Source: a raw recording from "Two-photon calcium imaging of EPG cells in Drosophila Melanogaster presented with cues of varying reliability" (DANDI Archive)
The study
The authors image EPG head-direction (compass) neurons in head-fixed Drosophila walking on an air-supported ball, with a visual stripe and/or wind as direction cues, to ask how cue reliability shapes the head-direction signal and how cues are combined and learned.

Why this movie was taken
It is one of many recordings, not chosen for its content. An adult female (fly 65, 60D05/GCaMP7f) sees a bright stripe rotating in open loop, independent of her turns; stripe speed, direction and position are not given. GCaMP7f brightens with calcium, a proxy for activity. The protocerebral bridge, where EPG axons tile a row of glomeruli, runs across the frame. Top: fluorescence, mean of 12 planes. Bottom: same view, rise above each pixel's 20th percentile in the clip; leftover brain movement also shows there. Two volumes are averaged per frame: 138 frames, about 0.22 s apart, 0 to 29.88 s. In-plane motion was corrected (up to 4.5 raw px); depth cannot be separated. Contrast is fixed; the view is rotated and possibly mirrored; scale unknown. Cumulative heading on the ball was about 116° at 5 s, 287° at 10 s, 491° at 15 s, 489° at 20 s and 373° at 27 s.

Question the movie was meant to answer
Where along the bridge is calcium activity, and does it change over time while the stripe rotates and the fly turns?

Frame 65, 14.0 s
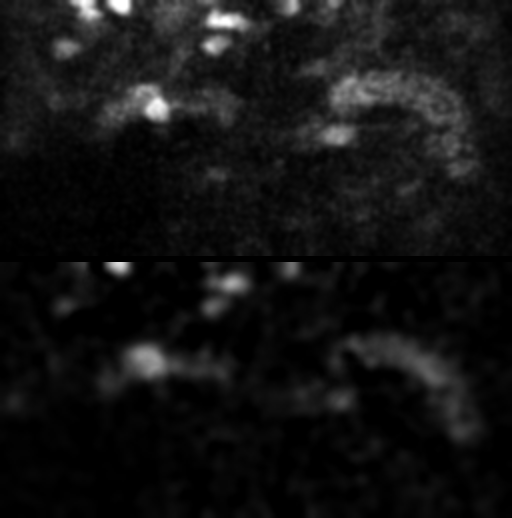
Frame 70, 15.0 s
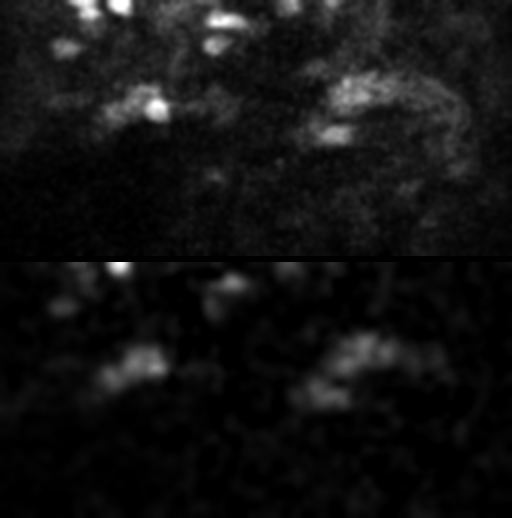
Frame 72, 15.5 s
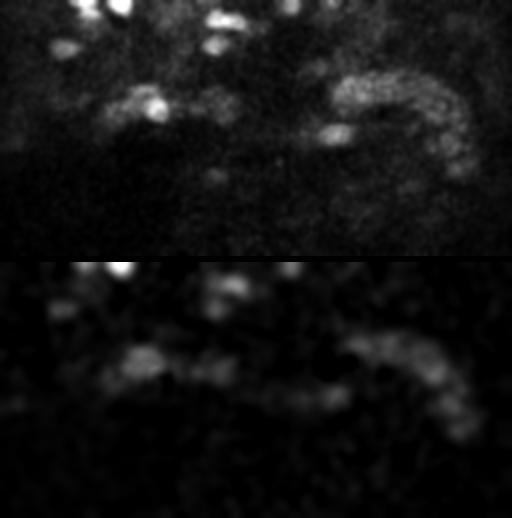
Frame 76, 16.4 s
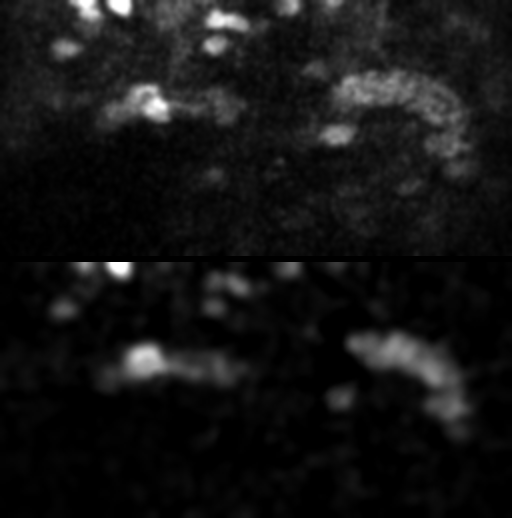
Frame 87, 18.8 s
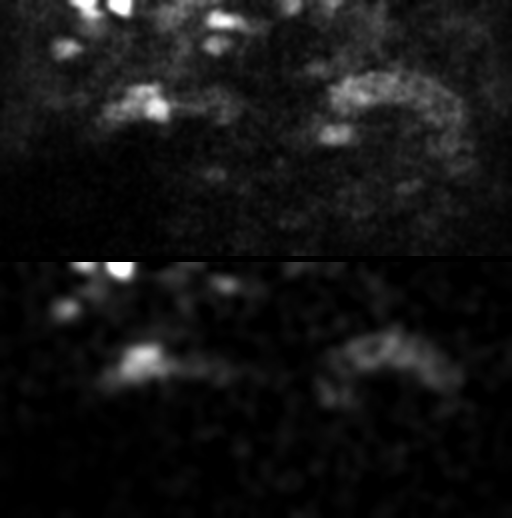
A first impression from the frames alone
EPG bump makes about one lap in one rhythm period, then only rocks: possible capture by the stripe followed by escape. Seen: between 13.5 and 15.5 s activity runs from outer limb over the crown to the inner arch and midline tip, then reappears at the outer end, with opposite shifts in the other half. From about 16 s a stronger bump only rocks by about a glomerulus. Noted earlier: the rocking period is about 1.9 s. The apparent lap lasts about the same time, which the notes do not point out. Inference: one rotating input could drag a weak, broad bump a full turn (a phase slip) but only tilt a strong one. That would be a switch between following and resisting the same stripe within one clip. A lap is not proven, because the bump could have turned back along the crown.

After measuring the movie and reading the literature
Fly compass rocks with stripe; lap unresolved
In one movie a fly's internal compass signal made one large swing at about 15 seconds and then rocked gently, with a weak rhythm of about 1.9 seconds that is probably the turning time of the stripe; the recording cannot tell whether the large swing was a full lap or a swing out and back.

The test this finding needs first, lap against reversal, came out undecided, and the stripe trace needed for capture is not in the file.

EPG neurons hold the fly's sense of direction as a bump along the protocerebral bridge. The first reader saw one apparent lap at 13.5-15.5 s, then rocking, and proposed that a rotating stripe captured a weak bump and lost a strong one.

One large swing is seen. The right-half bump goes from the crown to the inner arch by 15.05 s and is on the outer crown by 15.49 s. The other half moves in step (r = 0.87) and landmarks move little. Swings are smaller in 6 of 6 cycles from 17 s.

Whether it was a lap cannot be told. The shorter step on the right, 3 of 3 fits in a check and 4 of 5 left-half windows in a check favour a return. Smooth-path fits on the right favour a lap in 10 of 10 windows. Simulated laps and returns overlap, and the real score lies between them. I had argued that the crown would go dark in a lap; simulation shows it need not with so broad a bump, so I withdraw that. I put a return or exchange at about 50% and a lap at 35%.

Processing could contribute. Each frame averages two volumes, about 41 degrees of stripe motion at 189 degrees per second, and GCaMP decays slowly; both broaden the bump and blur direction. Averaging 12 planes hides depth changes. Percentile scaling of ROIs sets the baseline, which changes apparent laps when the bump is weak. The 30 s excerpt holds one event.

A 1.9 s rhythm is the largest peak in 3 of 3 other-fly stripe movies, and weak here. It is probably the stripe period, though no listed speed matches. Cycles classed as laps number 3, 0 and 8 of 14 in those movies. Only in the last did the fly barely turn; in the first, laps coincide with strong turning.

The strength gate finds no support: swing and vector length correlate negatively in 4 of 4 movies, as it predicts, but never significantly, and laps do not differ in strength in 2 of 2 flies. Cause and mechanism are untested.

The nearest opened paper, PMC5440168, speculates that weaker bumps are less stable. The source's Extended Data Fig. 7 (bottom) may already plot rotating-stripe responses; it could not be seen. What may be new is lap/rock alternation in one fly. The stripe trace and full-rate volumes would settle both questions.

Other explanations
1. True lap / phase slip (about 35%). For: right-half scores in checks, both ends partly active at 15.5 s, weak bump. Against: left half in 4 of 5 windows; a check fits; the lap would run outer to midline, opposite to all 11 classed laps in two other flies, though stripe direction and mirroring are unknown.
2. Amplitude exchange between two weak patches: part of the best explanation, not separable at 0.22 s per frame.
3. Self-turning (about 5%): heading 440, 471, 491, 480 deg over 13-16 s, only 1 Hz.
4. Brain motion or depth (about 5%): in-plane landmark motion small, but depth cannot be separated; image-registration x shift correlated -0.63 with rocking, probably but not provably because the bump biases it.
5. Strength-gated capture and escape (contained in 2 outcomes above; about 10% as the full mechanism). For: rho between swing and vector length is negative in 4 of 4 movies (-0.19, -0.21, -0.04, -0.31). Against: none is significant (p 0.29-0.89; 8, 14, 14, 14 cycles); in rec_15982036 swing grows with mean level (rho 0.75, p reported as 0.00); laps and non-laps do not differ in vector length or level in 2 of 2 flies (p 0.56-0.89). Samples are small.

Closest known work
Nearest opened: PMC5440168 (passages). Same: says cue jumps can reset the EPG bump (citing Seelig and Jayaraman 2015; Kim 2017), and speculates that a reduced bump amplitude destabilises the compass so that small turns give large bump movements. Differs: no fast rotating stripe in the passages read.
PMC12321575 (opened, passages): same data; bump follows or ignores 120 deg cue shifts. Differs: no within-block lap/rock description found.
PMC9729112 (opened, passages): stripe rotated in open loop at about 18 deg/s. Differs: about ten times slower.
PMC12724720 (opened, passages): bump-cue offset plasticity; no fast open-loop rotation found.
PMC4699100, PMC4752021: search abstracts only, not opened; attractor models tracking moving input.
Left as possibly new: lap and rock cycles alternating under a fast stripe with little turning, seen in 1 fly (rec_15982062), which may already be in Extended Data Fig. 7.

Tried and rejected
Crown darkness and least-modulated ROI as proof against a lap: rejected after simulation. The real least modulation over frames 67-75 is 0.27, below both simulated ranges (0.32-0.54 return, 0.30-0.52 lap), so it does not separate them. For reference, lap medians are 0.69 (fly 64) and 0.42 (fly 68), non-lap 0.44 and 0.29, p 0.059 and 0.225.
Equal counter-rotating components as proof of no lap: too strong; they are whole-clip averages, and rec_15982036 also has near-equal ones (0.094, 0.088).
Scalar spectra: 1.9 and 3.0 s compete.
Combined-half unwrapping: net 376 deg here is unreliable at vector length 0.09-0.18 and left-right coherence 0.56; it also disagrees with a check on when laps start in rec_15982103 (8.7 s vs 14.6 s).
Registration as a motion control: replaced by landmark centroids.

